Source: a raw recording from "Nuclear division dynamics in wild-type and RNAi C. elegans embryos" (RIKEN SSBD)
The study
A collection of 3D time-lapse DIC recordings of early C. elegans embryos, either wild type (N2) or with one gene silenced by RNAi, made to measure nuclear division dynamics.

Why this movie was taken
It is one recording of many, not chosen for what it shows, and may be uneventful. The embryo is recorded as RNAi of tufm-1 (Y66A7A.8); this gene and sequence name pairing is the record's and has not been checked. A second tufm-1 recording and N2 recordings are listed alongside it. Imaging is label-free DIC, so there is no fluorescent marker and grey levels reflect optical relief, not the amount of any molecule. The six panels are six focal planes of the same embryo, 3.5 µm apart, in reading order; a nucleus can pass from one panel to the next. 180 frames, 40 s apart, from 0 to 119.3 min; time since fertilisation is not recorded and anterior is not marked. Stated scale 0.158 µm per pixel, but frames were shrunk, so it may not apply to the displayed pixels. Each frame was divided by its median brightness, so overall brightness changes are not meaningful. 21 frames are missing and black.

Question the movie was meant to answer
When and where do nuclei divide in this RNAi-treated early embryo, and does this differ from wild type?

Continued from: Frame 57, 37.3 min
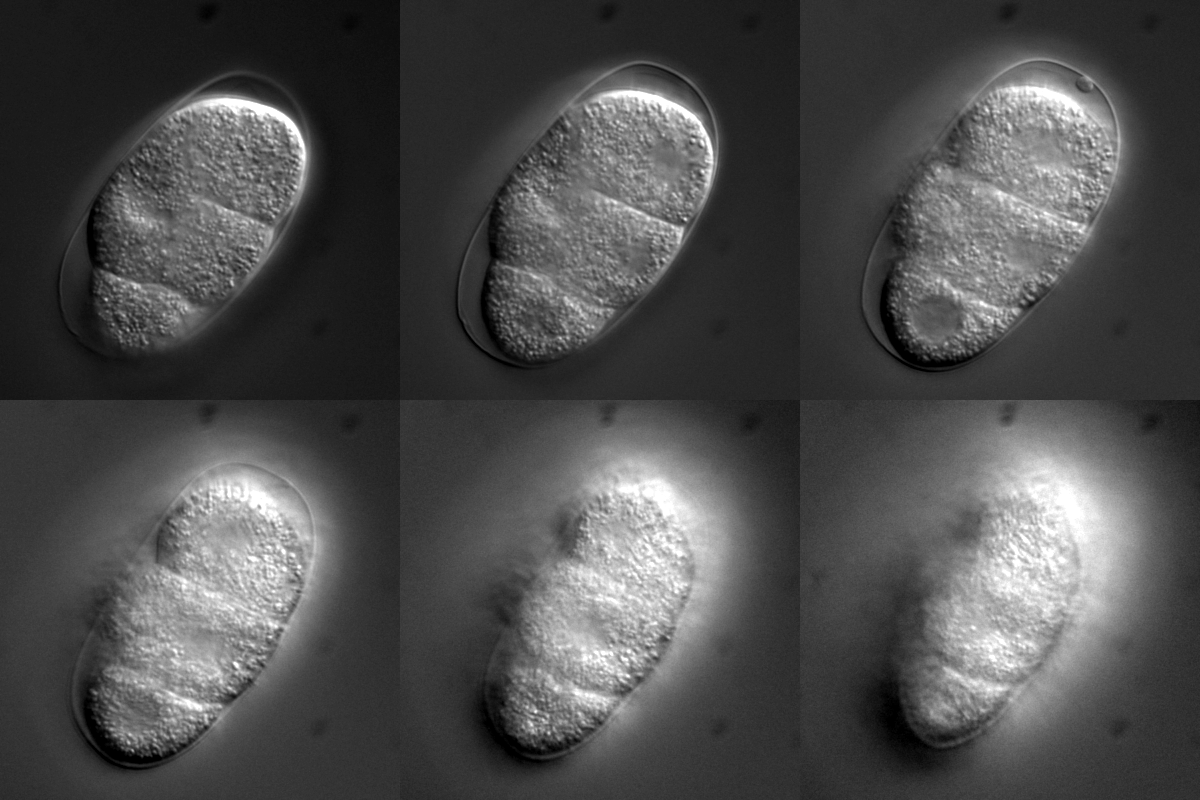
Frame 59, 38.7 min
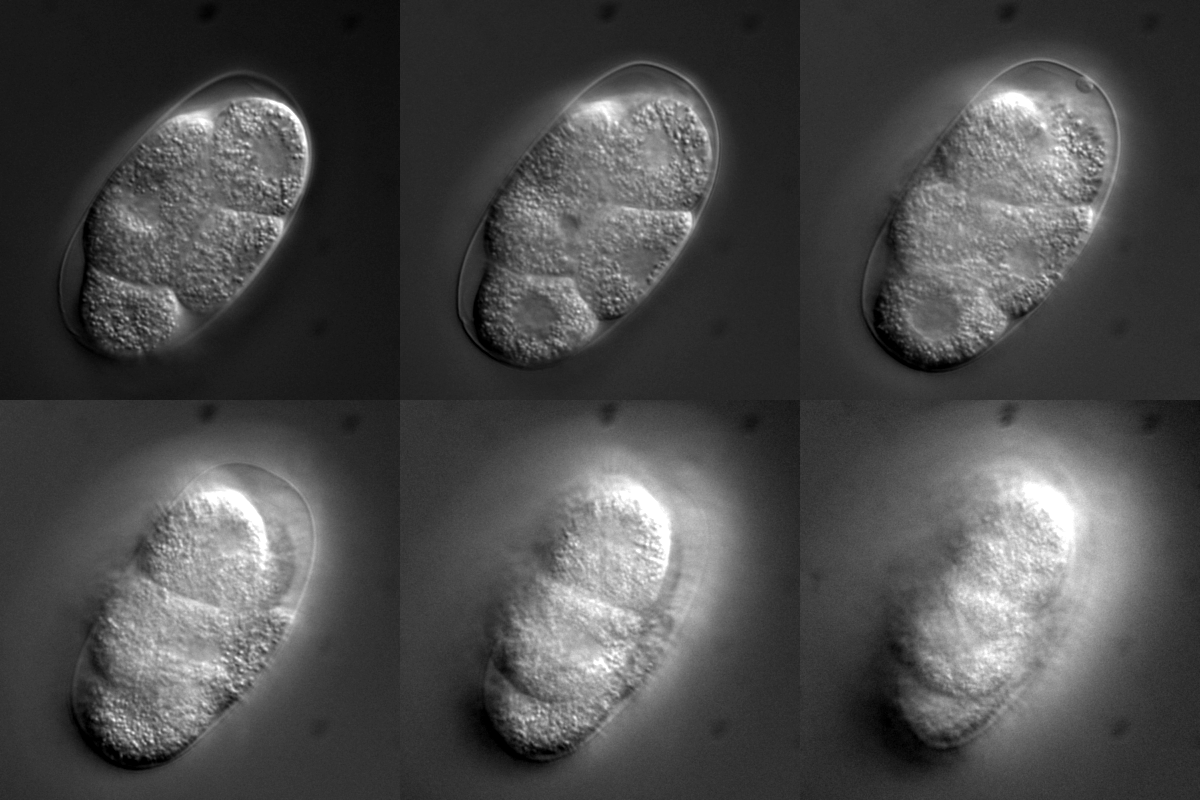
ABa and probably ABp have passed from anaphase into cytokinesis together, about two minutes after their envelopes broke down. ABa's anterior surface flattens and dents by 38.0 min. By 38.7 min a cleft separates a shallow lobe on one flank from a deeper lobe on the other. The middle cell changes in parallel: a lobe with a yolk-poor patch stays shallow on the same flank as ABa's, while a deep lobe bulges over P2. Its furrow is less clear, and closure is not established in either cell.

Both spindles therefore probably elongated across the long axis, tilted in depth. Wild-type ABa and ABp also divide roughly left–right, and actomyosin then skews the daughters; which lobe is left or right cannot be assigned here.

P2's nucleus remains a sharp disc but sits shallower, perhaps because the bulging neighbour displaces it. P2 has clearly not divided, and EMS still cannot be staged. AB-first ordering persists, with no evident mitotic arrest.

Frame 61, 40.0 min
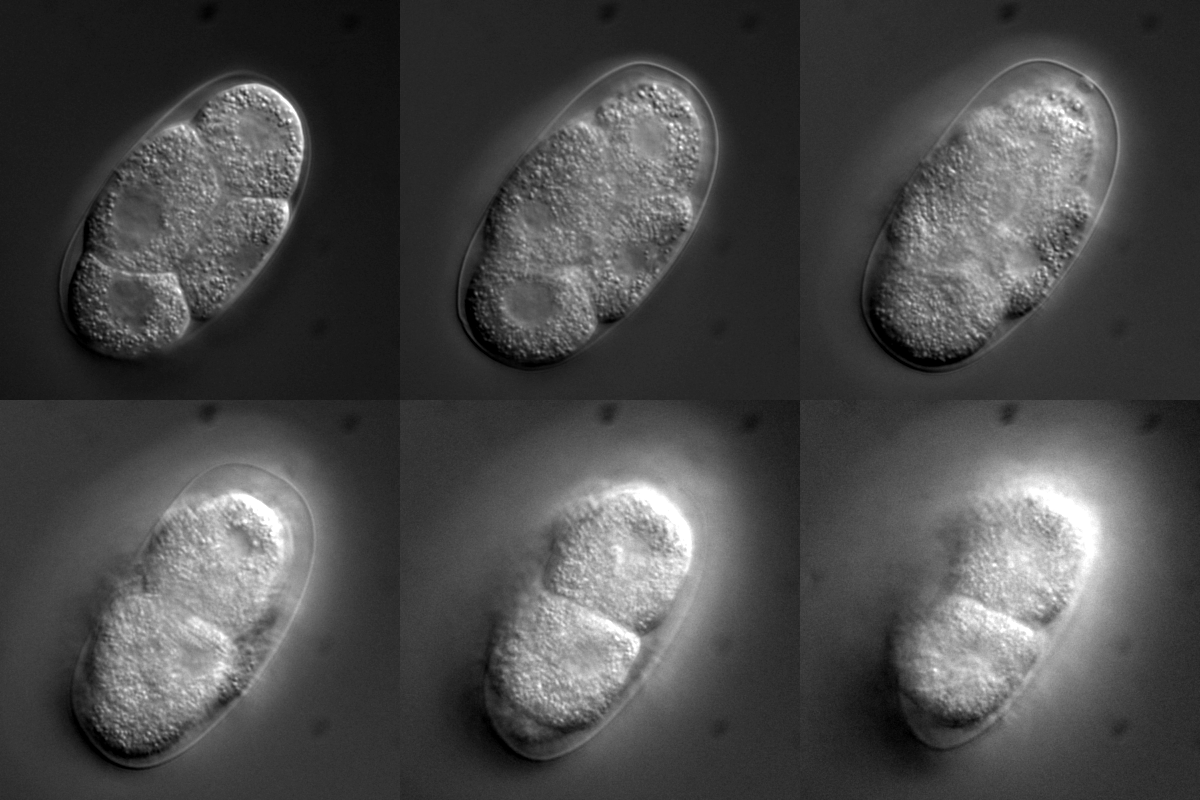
ABa and ABp have now almost certainly each finished cleaving, taking the embryo from four cells to six, with EMS and P2 undivided. Two AB granddaughters lie shallow and two lie deep, each pair meeting at a well-defined boundary. This supports the earlier reading of tilted spindles and also shows ABp's division more clearly, though midbody links could persist.

The daughters reposition as they separate: ABa's deep daughter shifts toward the EMS side by 39.3 min, while its shallow sister spreads into the anterior gap. Cortical tension and neighbour contacts probably drive this; chiral actomyosin flow may contribute, as it skews ABa and ABp in wild type [PMC7394549], but flow is not resolved. Clear discs in the shallow daughters by 40.0 min are probably reforming nuclei, with fainter candidates deep.

P2's nucleus remains large and bounded. EMS shows a rounded, bounded disc in its shallowest plane at 39.3 min, still present but less round at 40.0 min, so its nucleus is intact and the cell is still before envelope breakdown. AB-first order is preserved; EMS should divide next, before P2.

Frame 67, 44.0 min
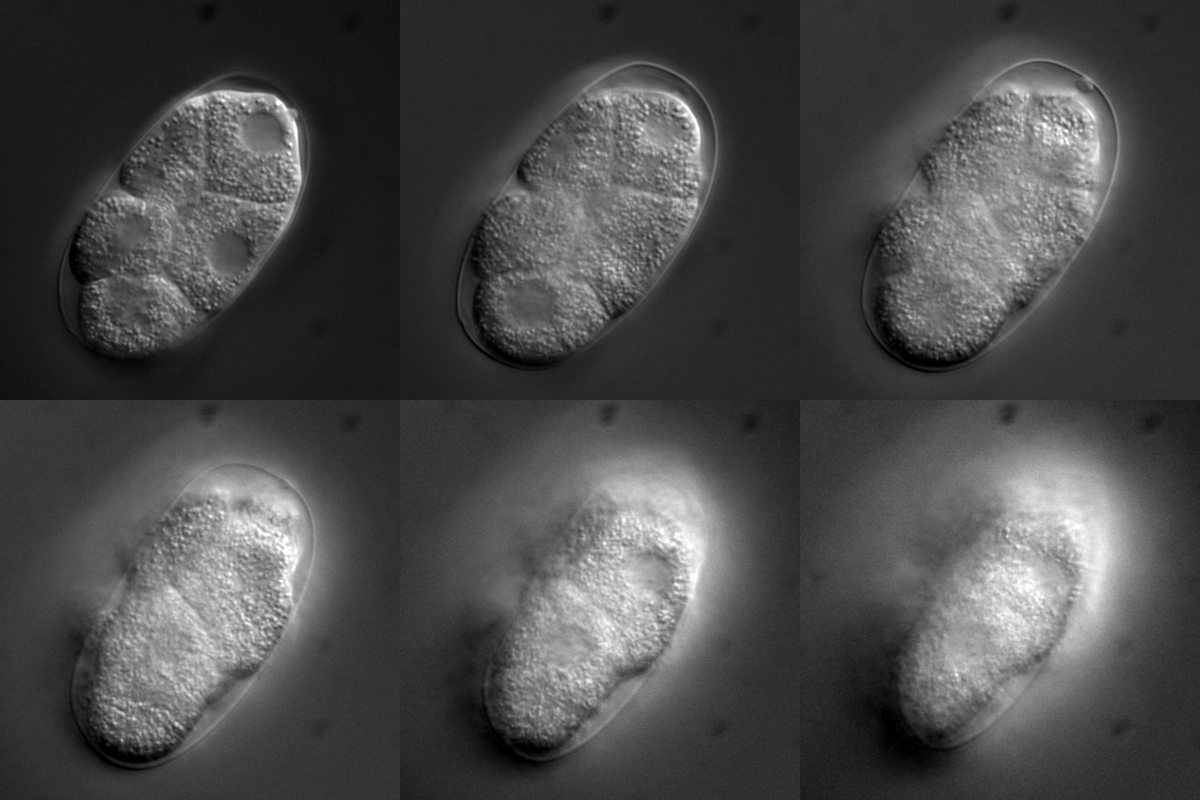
EMS divides along the anterior–posterior axis into anterior MS and posterior E, taking the embryo to seven cells while P2 remains undivided. EMS's nucleus, still a small disc at 40.7 min, gives way by 41.3–42.0 min to an elongated yolk-poor zone, suggesting envelope breakdown and spindle elongation. Its outer surface dents at 42.7 min, and a cleft separates the daughters by 43.3 min, although full closure is not established in deeper planes. In wild type, Wnt and Src signals from P2 orient this spindle and help specify E, the gut precursor; division axis alone does not show that fate.

The shallow AB granddaughters rebuild clear interphase nuclei, and discs also emerge in the deep pair. Those deep cells flatten together as their clefts relax, probably through falling mitotic tension and adhesion.

EMS furrows roughly four minutes after ABa and ABp. P2's bounded nucleus preserves the AB, EMS, then P2 order.

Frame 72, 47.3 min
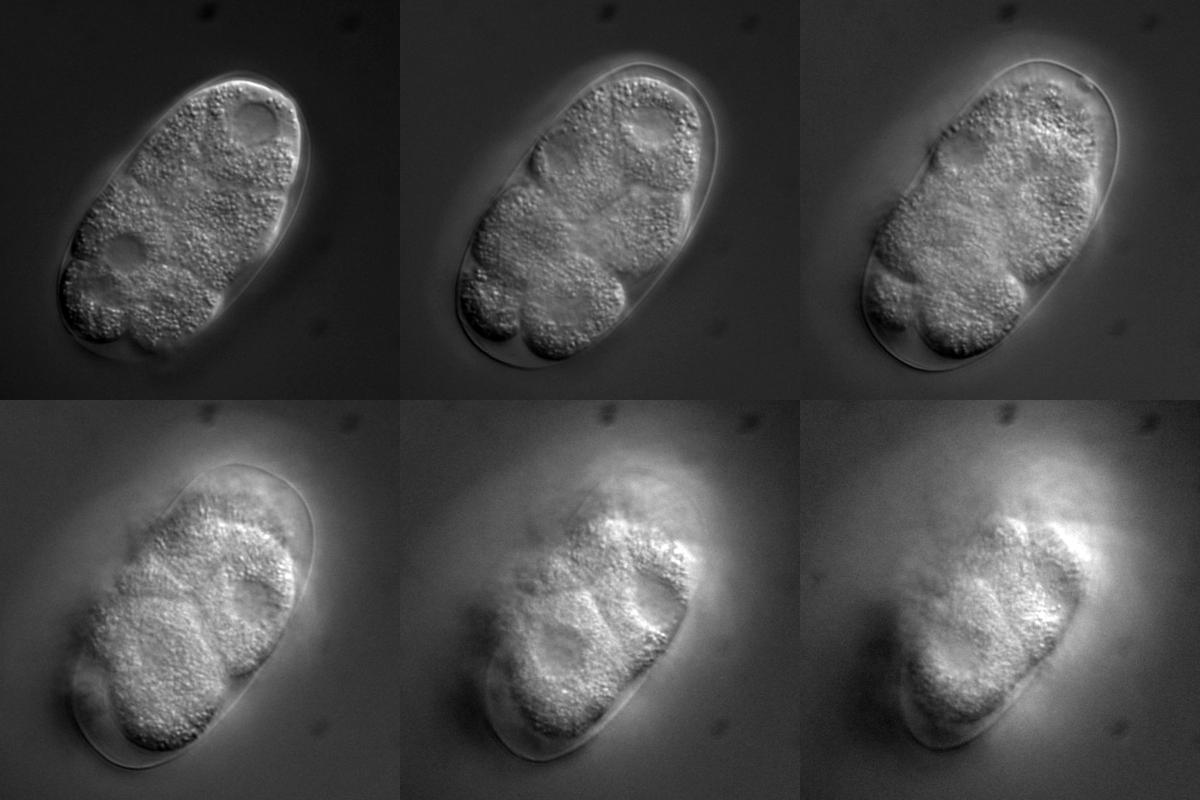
P2 divides last and unequally into a probable C and a smaller P3, taking the embryo to eight cells. Its nucleus loses its crisp edge after 44.7 min. By 46.0 min P2 is stretched across the embryo with an oval yolk-poor zone, so its envelope probably broke down in between. The posterior surface notches, and by 47.3 min a cleft separates the lobes in several planes, although complete closure is not established. The smaller lobe lies beside E, as expected after P2's reversed polarity sends germline fate toward the EMS side; fate itself is invisible.

P2 furrows about four minutes after EMS, completing the AB, EMS, P2 sequence without evident arrest. MS and E now have clear interphase nuclei, and nuclei in both deep AB granddaughters enlarge and sharpen, probably through nuclear import. The shallow ABp daughter loses its disc from the top plane; movement out of focus is likelier than mitosis, since its sisters remain in interphase.

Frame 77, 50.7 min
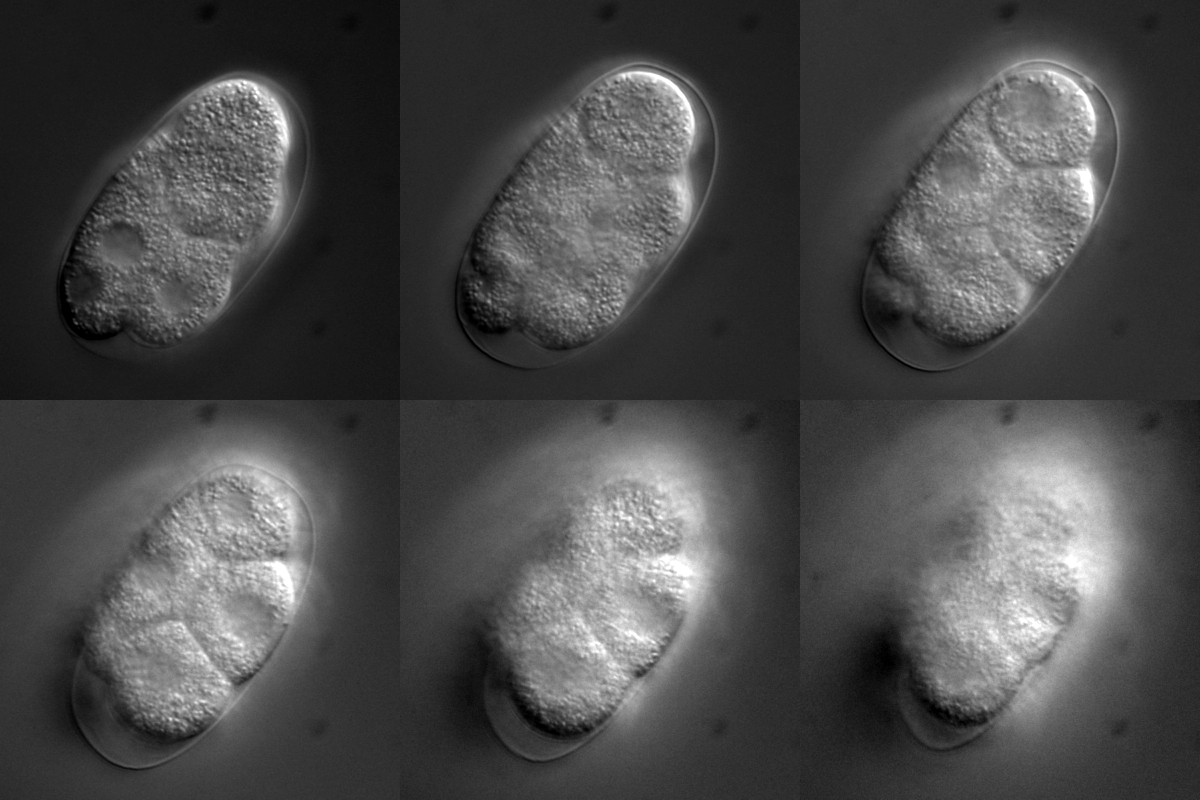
The four AB granddaughters are approaching their next round of mitosis while C and P3, the newest cells, rebuild their nuclei. In the deep pair, nuclei that were large and clear at 48.7 min fade by 50.7 min, the ABp daughter's more than ABa's. This suggests prophase or the start of envelope breakdown, although shifting focus contributes. A mitosis here, about 12 min after their birth, would fit AB's fast cycle. No new furrow is visible.

ABa's shallow daughter rounds up and sinks: its nucleus moves through roughly two planes and its outline blurs, while its body appears in deeper planes at the anterior end. Cortical tension, falling adhesion and crowding under the eggshell could each contribute. Both shallow AB granddaughters lie anterior to their deep sisters, matching wild-type chiral skew if shallow is left; this remains tentative.

A sharp C–P3 boundary at 48.7 min, then discs in both, supports completed cleavage. E and MS remain in interphase, so lineage order still looks normal.

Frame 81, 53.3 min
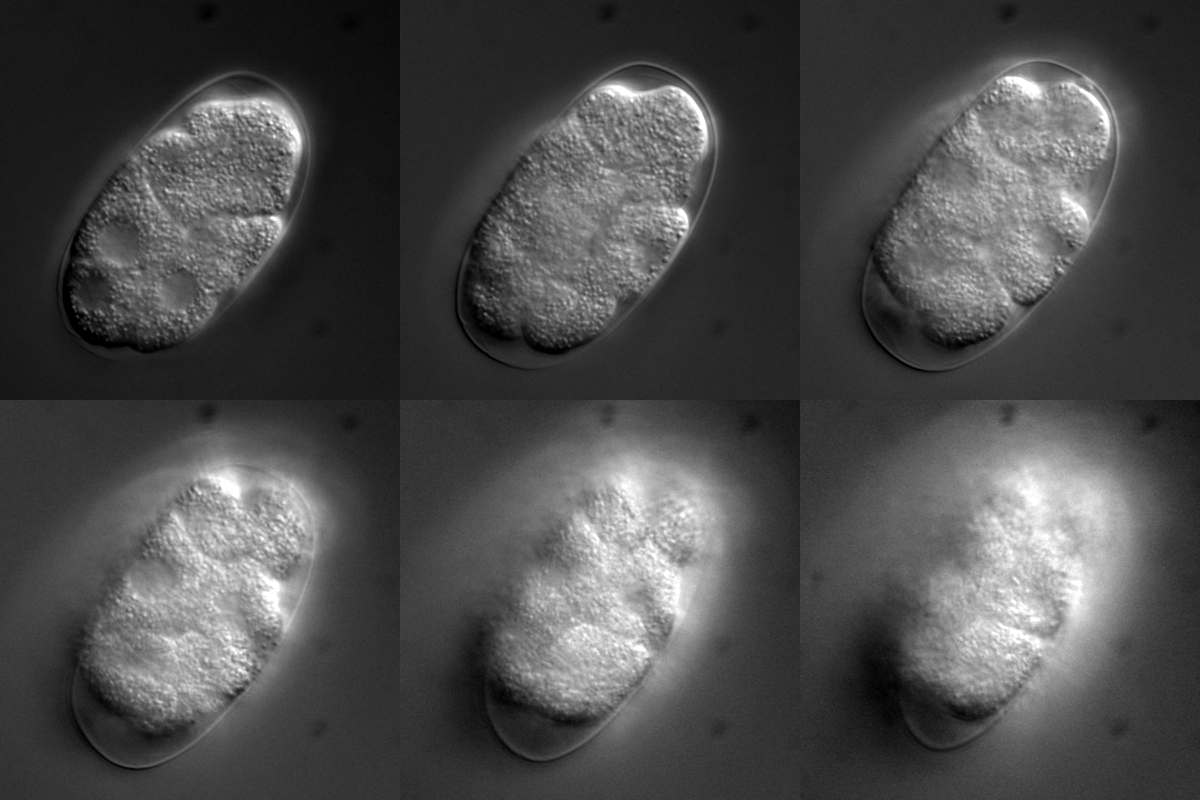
The AB granddaughters are dividing, starting the embryo's move from eight cells toward twelve. The rounded anterior cell, probably ABa's shallow daughter, is clearest: its nuclear area gives way by 52.0 min to a yolk-poor band stretched across the embryo, consistent with anaphase spindle elongation. Its anterior surface flattens and dents at 52.7 min, and a cleft splits it into two lobes by 53.3 min. The furrow cuts in from the free surface, and closure on the inner side is not established. Its earlier rounding and blurring were therefore probably mitotic rounding, not just crowding.

The deep AB cells also change shape, with new lobes along the flank and a rearranged boundary in deep planes, so they are probably dividing too, though individual furrows cannot be assigned.

The posterior nuclei stay clear, and a probable MS nucleus persists until at least 52.7 min, then appears deeper. Thus AB again divides before EMS descendants and P2's daughters, roughly 14 min after its last furrows, with no evident arrest.

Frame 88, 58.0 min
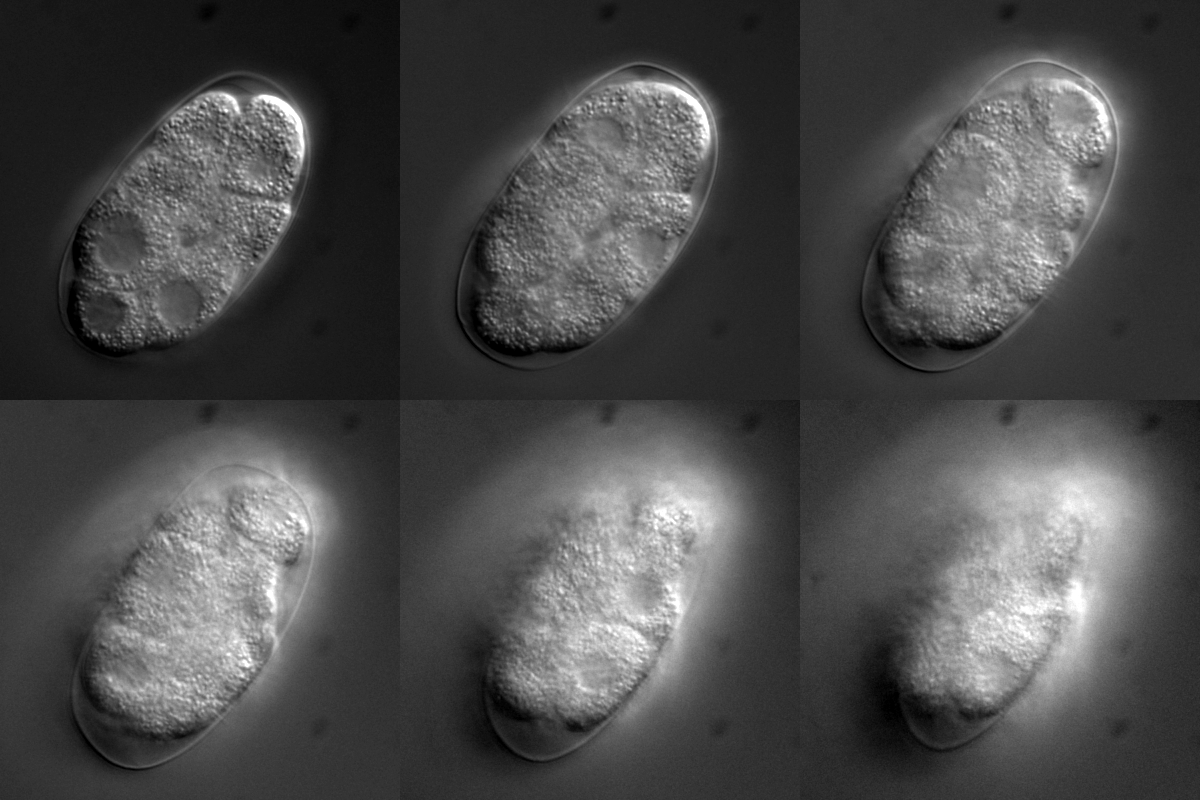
The four dividing AB cells have probably finished, bringing the embryo to about twelve cells, and their daughters are returning to interphase. The anterior cleft is deep by 54.0 min, with a sharp boundary between its lobes through several planes. The clefts and bulges along the flank and over the deep posterior cells then soften from about 56.0 min into broad contacts, as mitotic cortical tension probably falls and adhesion spreads. Clear discs appear in the anterior lobes and along the flank by 58.0 min, fitting nuclear envelope reassembly and import-driven swelling. Not every daughter or completed furrow can be traced.

The three posterior nuclei, probably E, C and P3, remain distinct and sharpen. The probable MS nucleus rises about one plane and looks larger but soft-edged by 58.0 min, perhaps nearing prophase, although focus contributes. With no EMS- or P2-lineage furrow visible yet, AB keeps its lead; MS and E should divide next.

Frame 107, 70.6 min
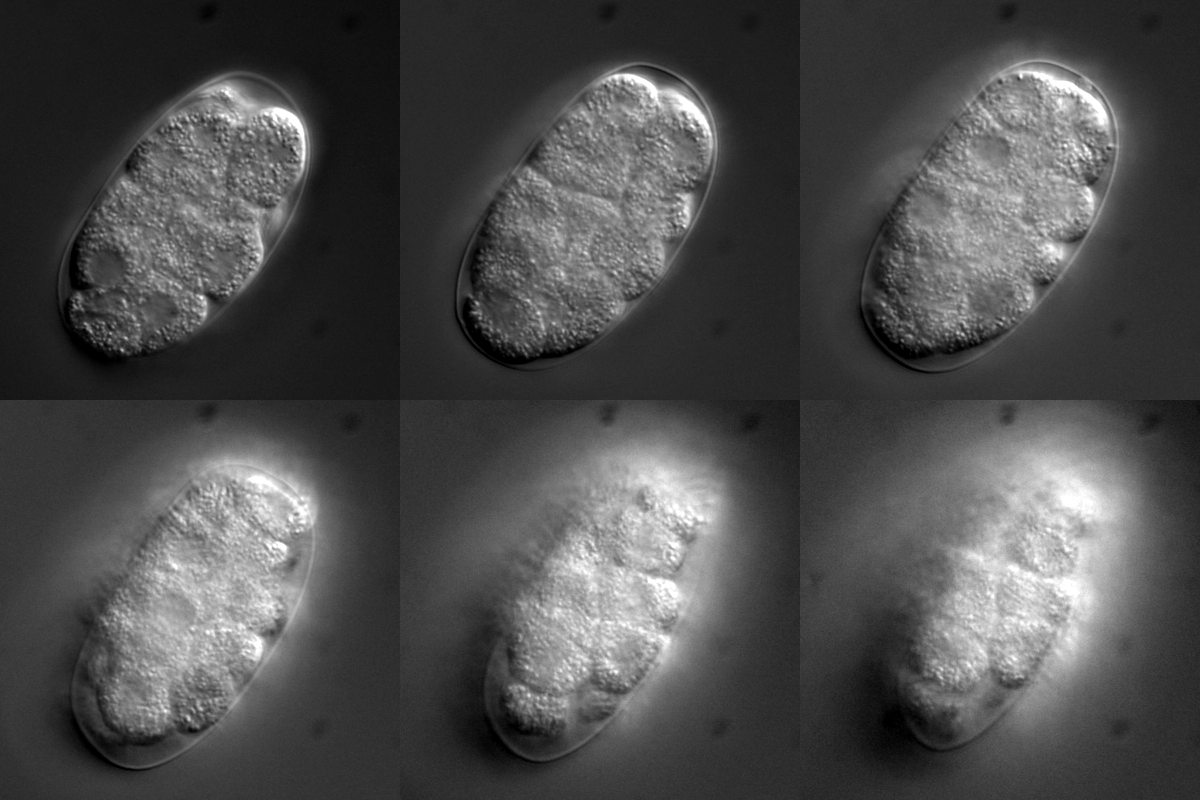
The MS, E and C cells take their turn dividing, and AB's eight cells then enter their next mitotic round, moving the embryo from about twelve cells toward twenty-four. MS leads: its large nucleus stretches at 58.7 min and is gone by 59.3 min, the ventral surface dents at 60.0 min, and by 60.6 min a cleft cuts off its anterior daughter; discs by 63.3 min are probably the MSa and MSp nuclei. E follows within about a minute or two: its nuclear area lengthens by 60.0 min, two lobes stand apart by 62.0 min, and a small disc fills each by 64.0 min, probably Ea and Ep.

C divides next. Its nucleus blurs and stretches by 64.0 min, the dorsal surface notches at 65.3 min, and two cells with small discs sit either side of a sharp boundary by 67.3–68.0 min. AB nuclei stay large and clear until 68.0 min, then fade by 69.3 min; by 70.6 min rounded lobes with sharp clefts line the deep flank, fitting mitotic rounding and cytokinesis. P3's nucleus, clear at 69.3 min, has gone by 70.6 min, so P3 is probably in mitosis.

Cycles of roughly 17 min for MS, 18 min for E and 16–17 min for AB show no gross arrest.

